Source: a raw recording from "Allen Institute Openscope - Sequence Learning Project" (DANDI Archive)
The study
Head-fixed mice on a running wheel passively watch three 2 s natural movie clips (A, B, C) before, during and after training on the fixed order A-B-C. Four visual cortical areas are imaged at two depths each, to ask whether neurons come to predict a learned sequence.

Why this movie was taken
It is one excerpt of many, from a random-order session with no earlier training on record, 45 min in. Awake female mouse 703102 (129 days, Cux2-CreERT2;Camk2a-tTA;Ai93) has GCaMP6f in upper-layer excitatory neurons (brighter when a cell fires). Two-photon, single plane, lateromedial area (LM), 265 µm deep. Left: fluorescence; right: the same field as dF/F against each pixel's clip median, 0 to +108%. 142 frames, about 0.42 s apart, each averaging 4 raw frames, 0 to 59.32 s; 1.19 µm per pixel. Onsets (s): A 0.8, 4.8, 12.8, 26.8, 38.8, 46.8; B 24.8, 32.8, 44.8, 50.8, 58.8; C -1.2, 2.8, 8.8, 14.8, 34.8, 36.8, 42.8, 48.8, 52.8, 56.8; grey 6.8, 10.8, 16.8-24.8, 28.8-32.8, 40.8, 54.8. Running 57-76 cm/s, except 32-48 at 30-39 s. Motion-corrected and smoothed; speckle is noise; averaging blurs fast events.

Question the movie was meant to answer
Which cells change brightness, when, and is there any relation to clips, grey screen or running?

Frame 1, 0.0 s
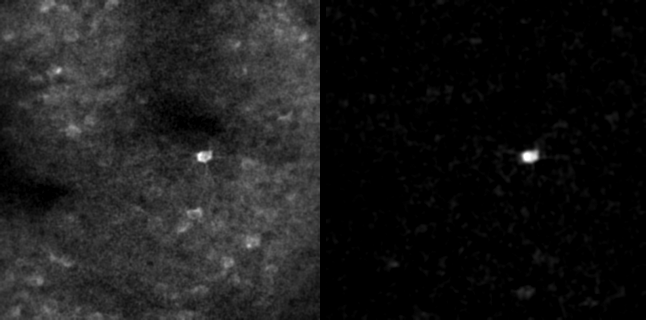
This is a sheet of upper-layer excitatory neurons in the lateromedial area, a higher visual area that receives input from primary visual cortex. Each labelled cell carries GCaMP6f; spikes open voltage-gated calcium channels, calcium binds the sensor, and fluorescence rises quickly then decays over some hundreds of milliseconds, so sustained brightness implies repeated firing. Many somata appear as dim rings because the sensor is largely excluded from the nucleus, set in a haze of dendrites and axons. The dark patches are probably blood vessels or their shadows. In other recordings, upper-layer cortex fires sparsely, and running can change the gain of visual responses. Here, random clip order and no recorded training provide a baseline: cells may follow a clip, grey screen or running, but a learned A-B-C prediction is not expected.

At this moment clip C has been on for 1.2 s and the mouse is running fast. One neuron near the middle of the field is strongly active, far above its own median, with thin processes, probably dendrites, faintly visible around its soma. Almost all other cells sit near baseline, including several with bright resting fluorescence; two faint patches toward the lower edge may be weak activity. One frame cannot say whether clip C drives the active cell.

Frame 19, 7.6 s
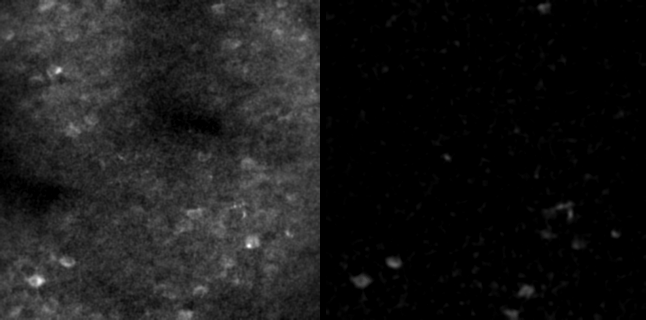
Activity passes between a few neurons while most of the sheet stays near baseline, the sparse firing expected of upper layers. The central neuron's calcium falls through the switch to clip A, leaving a faint trace at 1.3 s and almost none by 2.5 s. It stays dim at 3.8 s, 1.0 s into the next clip C, which weakens the idea that C drives it reliably. At 1.7 s, 0.9 s into A, a neuron right of centre fires briefly with calcium radiating into several dendrites, and is quiet by 2.1 s.

A lower-left neuron is strongly active late in A (2.5 s) and still in C, with calcium filling a dendrite at 3.8 s. It falls almost to baseline by 5.9 s, then fires again late in the second A and fades in grey, so no single clip accounts for it. A cell at the lower edge is bright 0.2 s into the second A; its spikes may belong to the end of C.

Now, 0.8 s into grey, several somata are modestly active, among them a second lower-left neuron about 40 µm from the first, and thin segments right of centre light up, probably neurites of an out-of-plane cell. Running stayed fast throughout, so speed alone does not explain this turnover.

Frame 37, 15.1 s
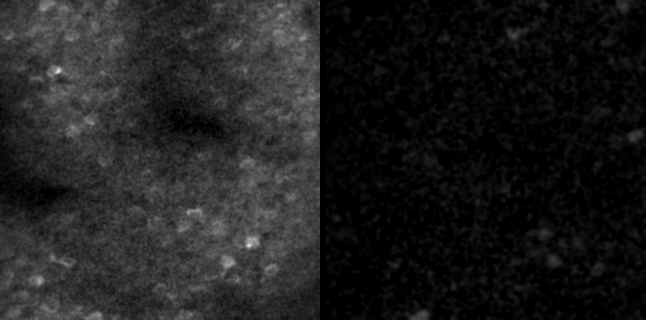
Grey screen, rather than any clip, now brackets the strongest firing. The first lower-left neuron falls to baseline by the onset of C (8.8 s) and stays there. The second lower-left neuron, its neighbour about 40 µm away, is silent 1.3 s into C, begins to brighten at 10.5 s, just before C ends, and by 11.4 s, 0.6 s into grey, is the brightest cell in the field. Calcium fills several of its dendrites, probably from a burst of spikes that also invaded them. Its soma is still bright at 12.6 s, though the dendrites, which usually clear calcium faster, have faded. It is almost at baseline 1.1 s into A. The early rise means grey may have boosted this burst but probably did not start it.

The thin segments right of centre and a small spot beyond them also light up again early in grey, as at 7.6 s, supporting a shared offset or grey response, though two grey periods could coincide by chance. A lower-edge neuron instead peaks at 8.8 and 12.6 s, late in grey. During A, an upper-left cell with bright resting fluorescence fires, with a process visible. It has dimmed 0.3 s into C, when activity is weak. Running stayed fast throughout, so it does not account for these differences.

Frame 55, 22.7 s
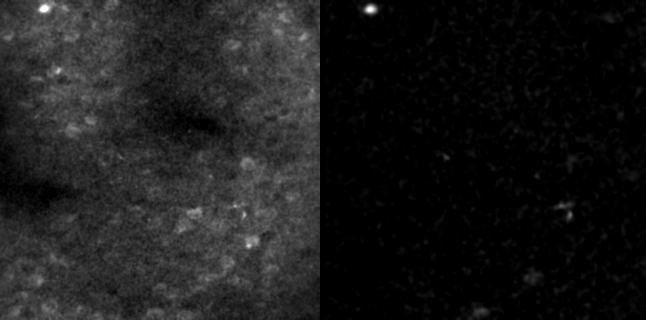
During this long grey screen most of the sheet falls quiet, but one neuron near the top left fires persistently. It is silent 0.9 s into grey, intensely bright by 18.5 s (1.7 s in), and still raised but dimmer at 22.7 s. That lasts longer than one burst would normally leave, so it probably kept spiking, driven by recurrent or internal input rather than a clip.

The second lower-left neuron, the one that burst at 11.4 s, was already active at 16.4 s, 0.4 s before C ended, and peaked 0.9 s into grey with calcium in several dendrites. Clip offset cannot have started this event, but the peak again falls within 1 s of the change to grey, so offset may have boosted it. The upper-left cell fires late in C, dims, then fires again at 18.9 s, and a right-hand neuron rises around C's end, peaks at 17.7 s and fades within about 1 s.

The thin segments return at 17.7, about 20 and 22.7 s, always in grey but not only after a clip ends, which weakens a pure offset response and favours grey itself. A spot about 150 µm away brightens with them while resting cells keep their position and shape, so this is probably one axon or neurite rather than a focus change. Running stayed fast.

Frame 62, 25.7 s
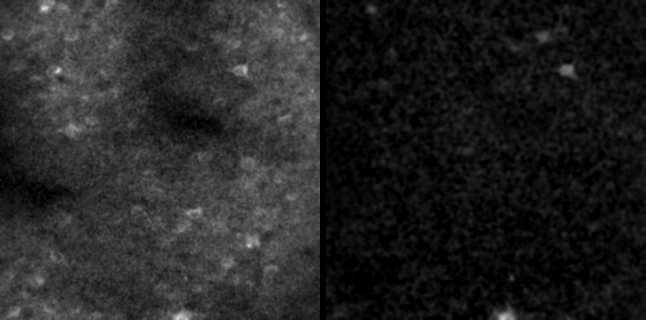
Clip B, the first B in this excerpt, brings a faint brightening of the whole field, while strong firing passes between a few cells. From 25.2 s, 0.4 s into B, background fluorescence rises by about 5%, more in bright neuropil than in the vessel shadows. It is probably pooled calcium in many dendrites and axons; in V1, neuropil responds to visual stimuli more reliably than neighbouring somata (PMC5519560). Resting cells keep their position and shape, so movement is unlikely, though some screen light could contribute because the vessel shadows brighten too.

The top-left neuron stays bright until about 24.4 s, then fades to a faint trace by 25.7 s. Its decline spans the onset, so its drive may simply have ended, or the clip may have helped suppress it. The thin segments right of centre fade by 23.6 s, still in grey.

A lower-edge neuron is already active at 24.4 s, before B, and brightens at 24.8 s as thin processes, probably its dendrites, light up. B therefore did not start this burst. It remains bright at 25.7 s, though the processes have faded.

An upper-right neuron first fires strongly at 25.7 s, 0.9 s into B, with a weaker neighbour, making it a better candidate for a B response; repeats must test this. Running stayed fast.

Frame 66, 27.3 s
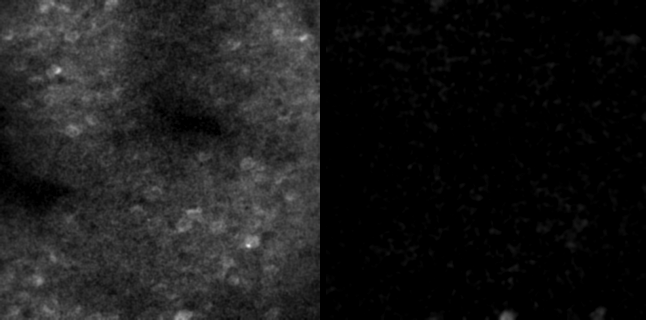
The population falls nearly silent through the second half of B and into A, with the lower-edge neuron the main exception. That cell declines smoothly from its peak at 24.8 s to about a third of it at 27.3 s, 0.5 s into A. Calcium from a brief burst clears much faster (GCaMP6f half-decay was 0.14 s in one Thy1 line, 0.35 s after viral expression, PMC4177405), so firing probably tapered off across B and A, though slow clearance after a very strong burst is possible. Its decline shows no break at the change from B to A, so neither clip visibly drives it.

The upper-right neuron drops to almost nothing by 26.1 s, and its weaker neighbour fades by 26.5 s. A few spikes and this fast sensor explain such a loss, so the brief event remains a possible B response, seen once. The diffuse brightening fades with them, within B, as expected of a transient response rather than steady drive.

A cell near the upper-right edge brightens weakly at 26.9 s, too soon after A's onset to credit A confidently. Another at the lower-right edge appears faintly at 27.3 s. Running remains fast despite the quiet.

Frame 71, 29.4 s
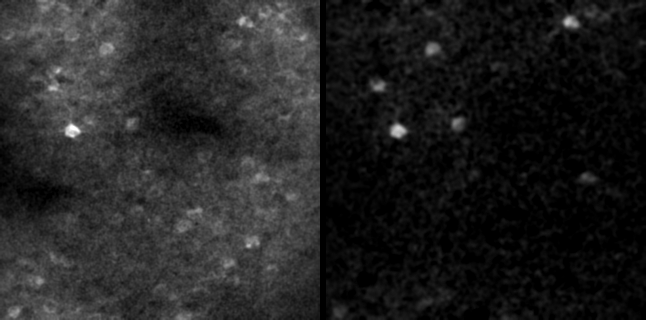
Activity recovers from the quiet of clip B, first late in clip A and then around the change to grey, with different neurons firing in turn. The lower-right-edge cell, faint before, fires strongly 1.0 s into A and fades within about 1 s, as expected for a brief burst. The lower-edge neuron's long episode fades to near baseline by 28.2-29.0 s. The upper-left cell shows a weak transient in A.

An upper-right neuron peaks at 28.6-29.0 s, then fades by 29.4 s as a close neighbour brightens. A left-hand neuron begins firing at 28.6 s, before A ends, and strengthens into grey, so offset cannot have started its activity. Three more left-hand somata appear only at 29.4 s, 0.6 s into grey. Resting cells keep their position and shape, so these are probably real transients that could share an offset response. A weaker diffuse brightening accompanies them, so the neuropil does not brighten for B alone.

The lower-left neuron that burst at 11.4 s stays silent at this change to grey, weakening a fixed grey response. Running stayed fast.

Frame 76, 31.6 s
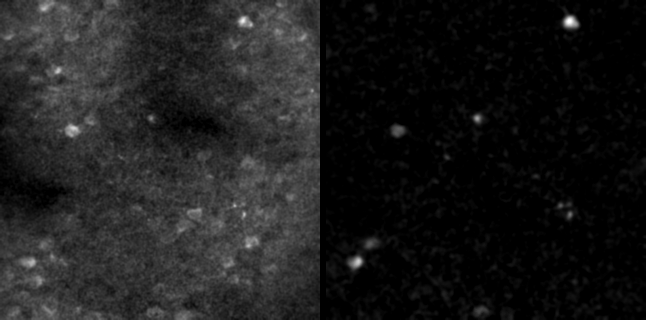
Two neurons dominate this grey screen, and their calcium then follows different courses. The left-hand cell and the upper-right cell both peak around 29.9-30.3 s, with calcium briefly visible in thin processes, probably dendrites filled during strong bursts. The left-hand cell then dims steadily, as expected once firing stops or slows. The upper-right cell remains bright to 31.6 s, so it probably keeps spiking without a clip.

The three left-hand somata that appeared together at 29.4 s almost vanish by 29.9-30.3 s. GCaMP6f can lose a few spikes' signal that quickly, so brief firing near the change to grey explains them. The uppermost returns weakly at 30.7 s with a process, so it probably fired again. A compact spot near the centre, smaller than a soma and perhaps a neurite, peaks at 31.1 s. By 31.6 s a further lower-left neuron, not the two seen earlier, strengthens beside a weaker neighbour.

The thin segments right of centre, now broken into puncta, light up again at 31.6 s, once more in grey, which strengthens their link to grey. They missed the first 2 s of this grey period, so the link is not fixed.

Running slows from about 30 s, but both main cells rose before that, and later changes diverge, arguing against one common running effect.

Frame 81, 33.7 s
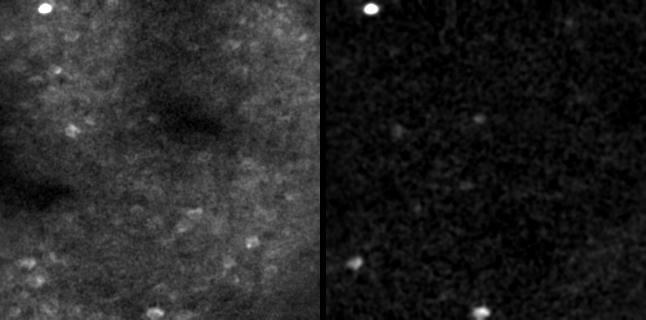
Two neurons take over late in the grey screen and carry their activity into clip B, whose onset brightens the field again. A lower-edge neuron brightens sharply at 32.0 s, and the top-left neuron, the one that fired through the long grey screen, goes from baseline to intensely bright at 32.4 s. Both precede B's onset at 32.8 s, so B started neither. The top-left cell stays bright 0.9 s into B, which weakens the idea that this clip suppresses it. It again starts about 1.6 s into a grey presentation, so late-grey or internally generated drive fits better, and slower running may contribute.

The diffuse brightening returns by 33.2 s, 0.4 s into B, with the delay and the size of about 5% seen in the first B, so the neuropil seems to follow B more faithfully than single somata do.

Meanwhile the upper-right cell's calcium falls to almost nothing by B onset, ending its long episode, while the left-hand cell fades to a faint trace. The compact central spot peaks again at 32.8 s, then fades. The lower-left neuron dims through late grey and recovers by 33.7 s, a possible B response, though it was already active in grey. No upper-right neuron fires clearly 0.9 s into this second B, so that earlier candidate is not repeated.

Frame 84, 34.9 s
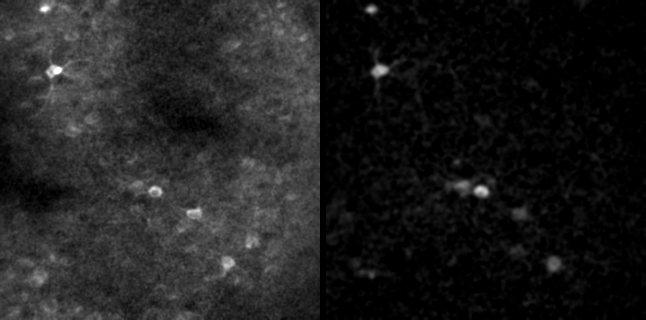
A new set of neurons takes over late in clip B, as the cells carried over from grey wind down. A lower-right neuron goes from baseline at 34.1 s to the brightest cell in the field at 34.5 s, 1.7 s into B. Calcium fills several dendrites, probably from a strong burst. By 34.9 s its soma has dimmed sharply and its dendrites have faded, so firing probably stopped or slowed. No such burst appeared late in the first B, which argues against a reliable response to that part of the clip.

At 34.9 s the upper-left cell fires, with several processes filled, alongside a central neuron and weaker neighbours. C began only about 0.1 s earlier, too recently to explain these rises after visual and sensor delays. The upper-left cell has also fired in A, C and grey, so it shows little clip preference.

The lower-edge neuron falls to baseline and the top-left neuron clearly dims. Slower running continues, but these opposite changes do not suggest one common effect.

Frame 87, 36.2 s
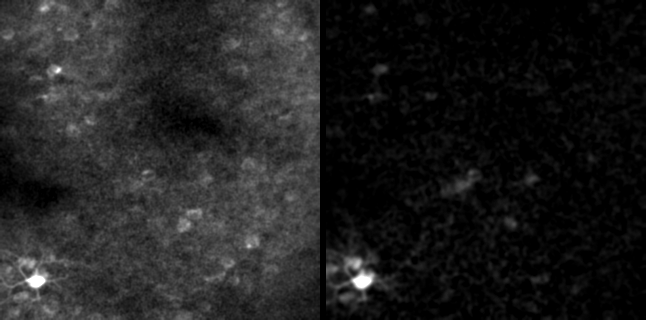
A pair of neighbouring lower-left neurons takes over during clip C, and one of them ends in an intense burst. The upper neighbour leads at 35.3 s, 0.5 s into C, and the lower cell nearly matches it by 35.8 s. At 36.2 s the lower cell surges, with calcium filling dendrites all around its soma, probably from a rapid run of spikes that invaded them. Shared input could explain the paired rise, although light from the bright cell may add to its neighbour's signal.

The lower cell is the neuron that burst at 11.4 and 17.7 s. Each of its strong events began late in C; the first two peaked just after the change to grey, but this one peaks within C, so grey is not required. That revives a loose link to C, though the cell was silent through the C at 2.8 s.

The upper-left cell's dendrites clear before its soma dims, as expected after a burst, while the top-left and central cells fade. Two right-hand cells flicker at 35.8 s. Running remains slower, without a common effect.

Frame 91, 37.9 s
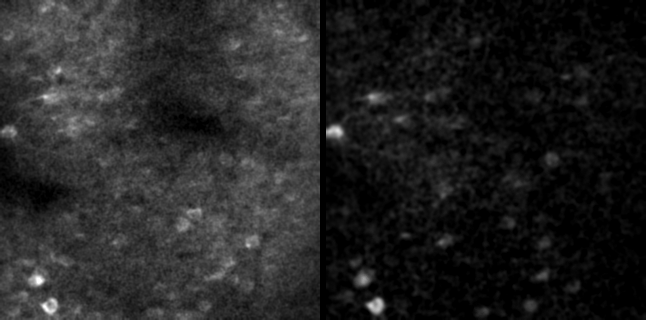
The lower-left neuron's burst winds down across the change from one C to the next. Its dendrites are fading by 36.6 s while the soma stays intense, then the soma dims steadily to 37.9 s, as expected when calcium leaves thin processes first. Its upper neighbour fades alongside it, while a cell just below peaks briefly at 36.6 s and is gone by 37.9 s. At 1.0 s into the first C the bursting cell was building; at 1.1 s into this repeat it is still falling, so the link to C gains no support yet, although adaptation could mask a response.

A lower-right neuron rises at 37.0 s, only 0.2 s into the second C, peaks at 37.4 s and is nearly silent by 37.9 s, probably a short burst.

A left-edge cell and another lower-left cell, its nucleus dark within a bright ring, then appear abruptly, as does a second upper-left soma with thin streaks beside it, probably its neurites. Resting cells keep their position and shape, so these are probably real firing rather than movement or refocusing. Slower running continues throughout this turnover.

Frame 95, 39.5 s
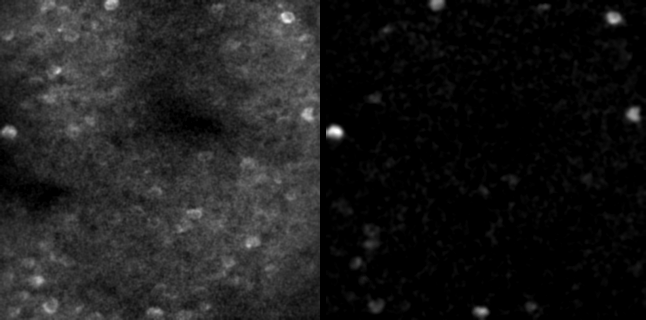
Firing becomes unusually widespread late in clip C, then passes to a different set early in clip A. At 38.3 s, 1.5 s into C, more than ten neurons and neurites are bright together, the most so far. The left-edge neuron strengthens and stays bright into A, while the lower-left ring-shaped cell fades smoothly. The second upper-left neuron, about 35 µm from the cell with bright resting fluorescence, peaks with its processes filled, so the streaks at 37.9 s were its neurites beginning to fill. Its dendrites clear before its soma, which is faint by 39.5 s.

Two lower-edge cells fire in turn: one peaks at 38.3-38.7 s, the other at 39.1 s, having begun just before A, so A did not start either rise.

By contrast, a top-edge neuron appears abruptly 0.3 s into A, and an upper-right and a right-edge neuron appear weakly then and strengthen by 39.5 s, making them candidates for an A response. However, running speeds up at about the same time, so later A repeats at steady speed must separate the two. More cells have been active during this slower running than earlier, which one slow episode cannot tie to speed.

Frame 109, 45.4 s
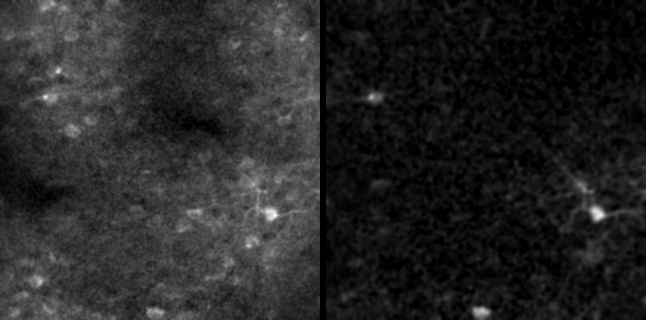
One right-edge neuron now tracks clip A most closely, while other cells burst on their own schedules. It is bright 1.6 s into A and near baseline as grey begins. The upper-right neuron seen at 39.5 s fades within A, and a different upper-right cell takes over at 40.4 s and stays raised into grey. Running remains fast while the right-edge cell falls silent, so speed alone does not explain it; the A at 46.8 s will test the response.

In grey, the lower-left burster fires strongly at 41.7 s and fills its dendrites, which clear by 42.5 s with its soma dimmer. This is the third of its bursts to peak within 1 s of a change to grey, now after A rather than C. The thin segments right of centre return at 42.5 s, again in grey. A lower-edge neuron is bright in A, C and now B, so it shows no clip preference. The second upper-left neuron fires 1.4 s into C, close to its phase in the previous C, and is still active in B.

The diffuse brightening returns for a third time 0.6 s into B. A lower-right neuron, silent just before B and rising by 45.0 s, is now intense, with several dendrites filled, a B candidate though its rise begins very early in the clip.

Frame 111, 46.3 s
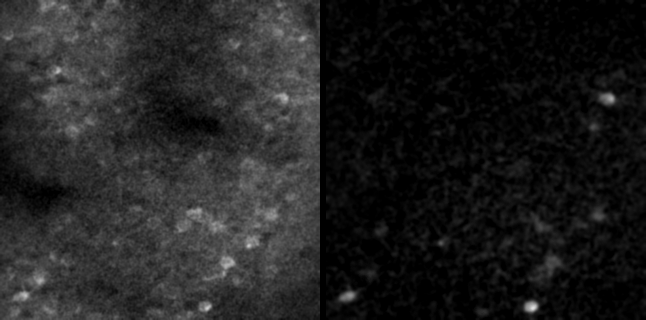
Firing turns over almost completely during the second half of clip B. The lower-right neuron's dendrites lose their calcium by 45.9 s while its soma is still bright, and the soma is faint by 46.3 s. That order fits a real, short burst. It is not the lower-right cell that burst late in the second B, which lies about 80 µm away, so neither cell has yet repeated its response to B.

The second upper-left cell and the active lower-edge cell also fade. In their place, an upper-right neuron and a lower-left neuron start at 45.9 s, 1.1 s into B, and strengthen by 46.3 s, when another lower-edge cell rises abruptly. All three precede A at 46.8 s, so A cannot have started them. This upper-right neuron is neither the A candidate nor the cell from the first B, so it is a new possible late-B cell that only repeats can test. The three B clips so far have thus recruited different somata although each brightened the field. Fast running continues without a common effect.

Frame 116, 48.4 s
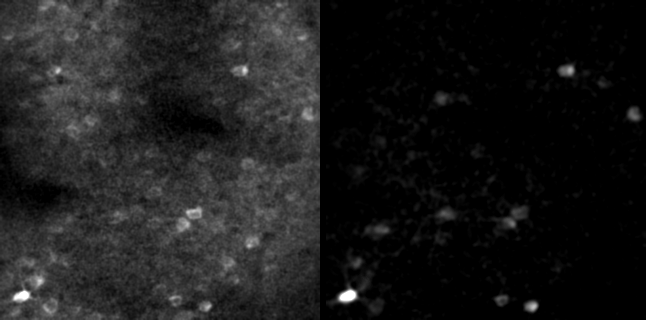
Clip A again recruits the right-edge neuron, strengthening the case for an A response in that cell. It rises by 47.5 s, 0.7 s into A, dips at 48.0 s and is raised again at 48.4 s, as it did with a similar dip in the A at 38.8 s. The response recurs during steady fast running, so acceleration is not required, though it was absent from the four earlier As. The upper-right cell that joins it at 48.0-48.4 s is not the one from 39.5 s. It is the neuron that fired in the first B at 25.7 s, so it shows no clean preference for A or B.

The upper-right neuron that fired late in B and the lower-left neuron beside the lower edge lost most of their signal between 46.3 and 46.7 s, a loss GCaMP6f permits after a few spikes.

That lower-left neuron reignites at 48.0 s and is intense by 48.4 s, with dendrites filling, before C begins. It is separate from the lower-left cell that fired late in the first A, so this burst starts in A without showing a repeated A link. A central pair fires more weakly, and another left-hand cell flashes at 48.0 s.

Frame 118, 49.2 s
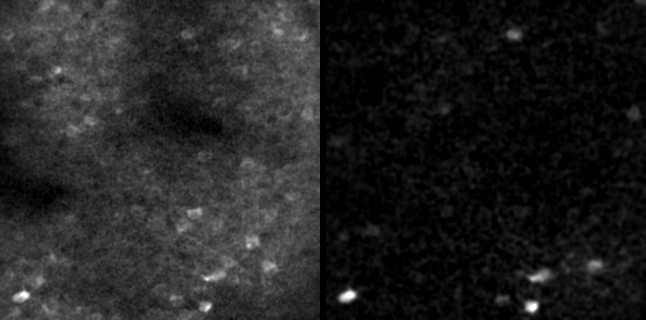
The A-period activity collapses around the switch to clip C, while two neurons carry their firing across it. The upper-right neuron goes from bright at 48.4 s to almost nothing by 48.8 s, and the right-edge cell nearly vanishes, leaving at most a weak trace at 49.2 s. Resting cells keep their position and shape, and GCaMP6f can lose a few spikes' signal this quickly, so both cells probably stopped firing near A's end.

The lower-left neuron's dendrites clear by 48.8 s while its soma stays bright, as expected after a burst. A lower-edge neuron, already active in A, strengthens by 48.8 s and remains bright, so C started neither. In the central pair, the upper cell brightens as the lower fades, and both are near baseline by 49.2 s.

A top-edge neuron and two lower-right cells, one with a short process, appear 0.4 s into C as the background brightens. The cell with the process is the neuron that fired early in the C at 36.8 s, so it is a C candidate with a similar phase in two clips, although other Cs passed without it. Running stays fast.

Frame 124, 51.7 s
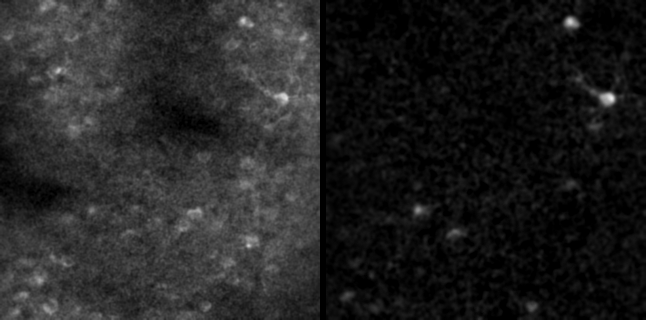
Firing moves from the lower-left and lower-right cells late in C to upper-right neurons around B. The two lower-right cells fade gradually from 49.6 to 50.5 s, a calcium-like decline that keeps them as C candidates. The top-edge cell is gone by 49.6 s, as after a few spikes. As the lower-left neuron dims, a close neighbour becomes intense at 50.1 s, late in C, and fades steadily after 50.5 s.

A top-right neuron fires at 49.6 s, dims, then bursts at 50.9 s with calcium in several dendrites. That is only 0.1 s into B, too early for B to have driven it. Its dendrites clear by 51.3 s, before the soma dims.

The diffuse brightening returns by 51.3 s, as in every B so far. Another upper-right neuron bursts at 51.7 s, 0.9 s into B, filling its dendrites, just after a weaker cell below it peaked. It is the neuron that started 1.1 s into the previous B, so it becomes the best single-cell B candidate, though it was silent in the first two Bs. The lower-right cell that burst early in the last B is silent, weakening its case. Running stays fast.

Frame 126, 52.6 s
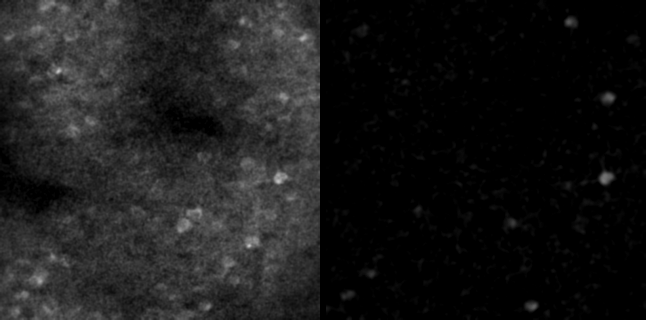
A right-hand neuron takes over late in clip B as the upper-right bursts wind down. It is silent at 52.2 s, then by 52.6 s, 1.8 s into B, it is the brightest cell, with thin processes beginning to show, probably dendrites filling during a new burst. It lies well above and to the right of the lower-right cell that burst 1.7 s into the second B, about 120 µm away, so the two do not make one repeating late-B response. Different cells instead end each B.

The upper-right neuron's dendrites partly clear by 52.2 s while its soma stays intense, then the soma dims sharply at 52.6 s. The diffuse brightening ends in the same frame, but its few per cent cannot account for the soma's loss, so firing has probably stopped, before the clip does. The top-right cell declines more gradually. A lower-edge cell strengthens at 52.2 s and persists more weakly, while the lower cell of the central pair rises only slightly. Running stays fast throughout.

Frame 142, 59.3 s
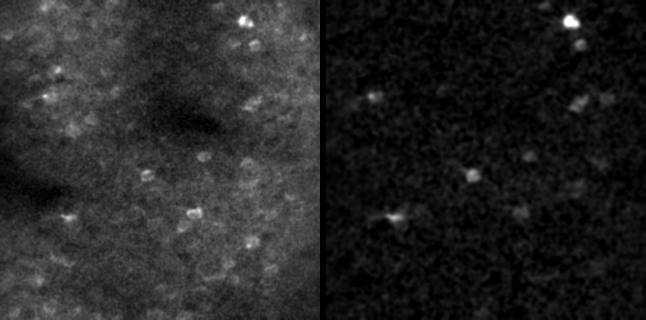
A central neuron fires strongly in two successive C clips, making it a leading C candidate. It is raised 1.0 s into the first and intense by 1.9 s, falls to baseline in grey, then is intense again 1.3 s into the repeat. It is the neuron active 1.2 s into C at the start, though most Cs between left it weak or silent. The second upper-left neuron fires 1.7 s into the second C, close to its phase at 38.3 and 44.2 s.

The first lower-left neuron fills a dendrite 1.1 s into the first C but is silent in the second. The other lower-left burster peaks at 55.5 s, 0.7 s into grey, its fourth peak within 1 s of a change to grey. The thin segments return at 56.4 s, also in grey. A left-hand neuron bursts before grey and is still decaying 1.2 s into it. The top-left neuron is intense by 56.8 s, as C begins, so late-grey drive probably started it, as at 18.5 and 32.4 s.

The top-right neuron strengthens from late C into B, as around 50.9 s, but it also fired in earlier grey. At 59.3 s the whole field brightens again, as in every B. Running stays fast, so speed does not set which cells fire; clip links remain tentative.

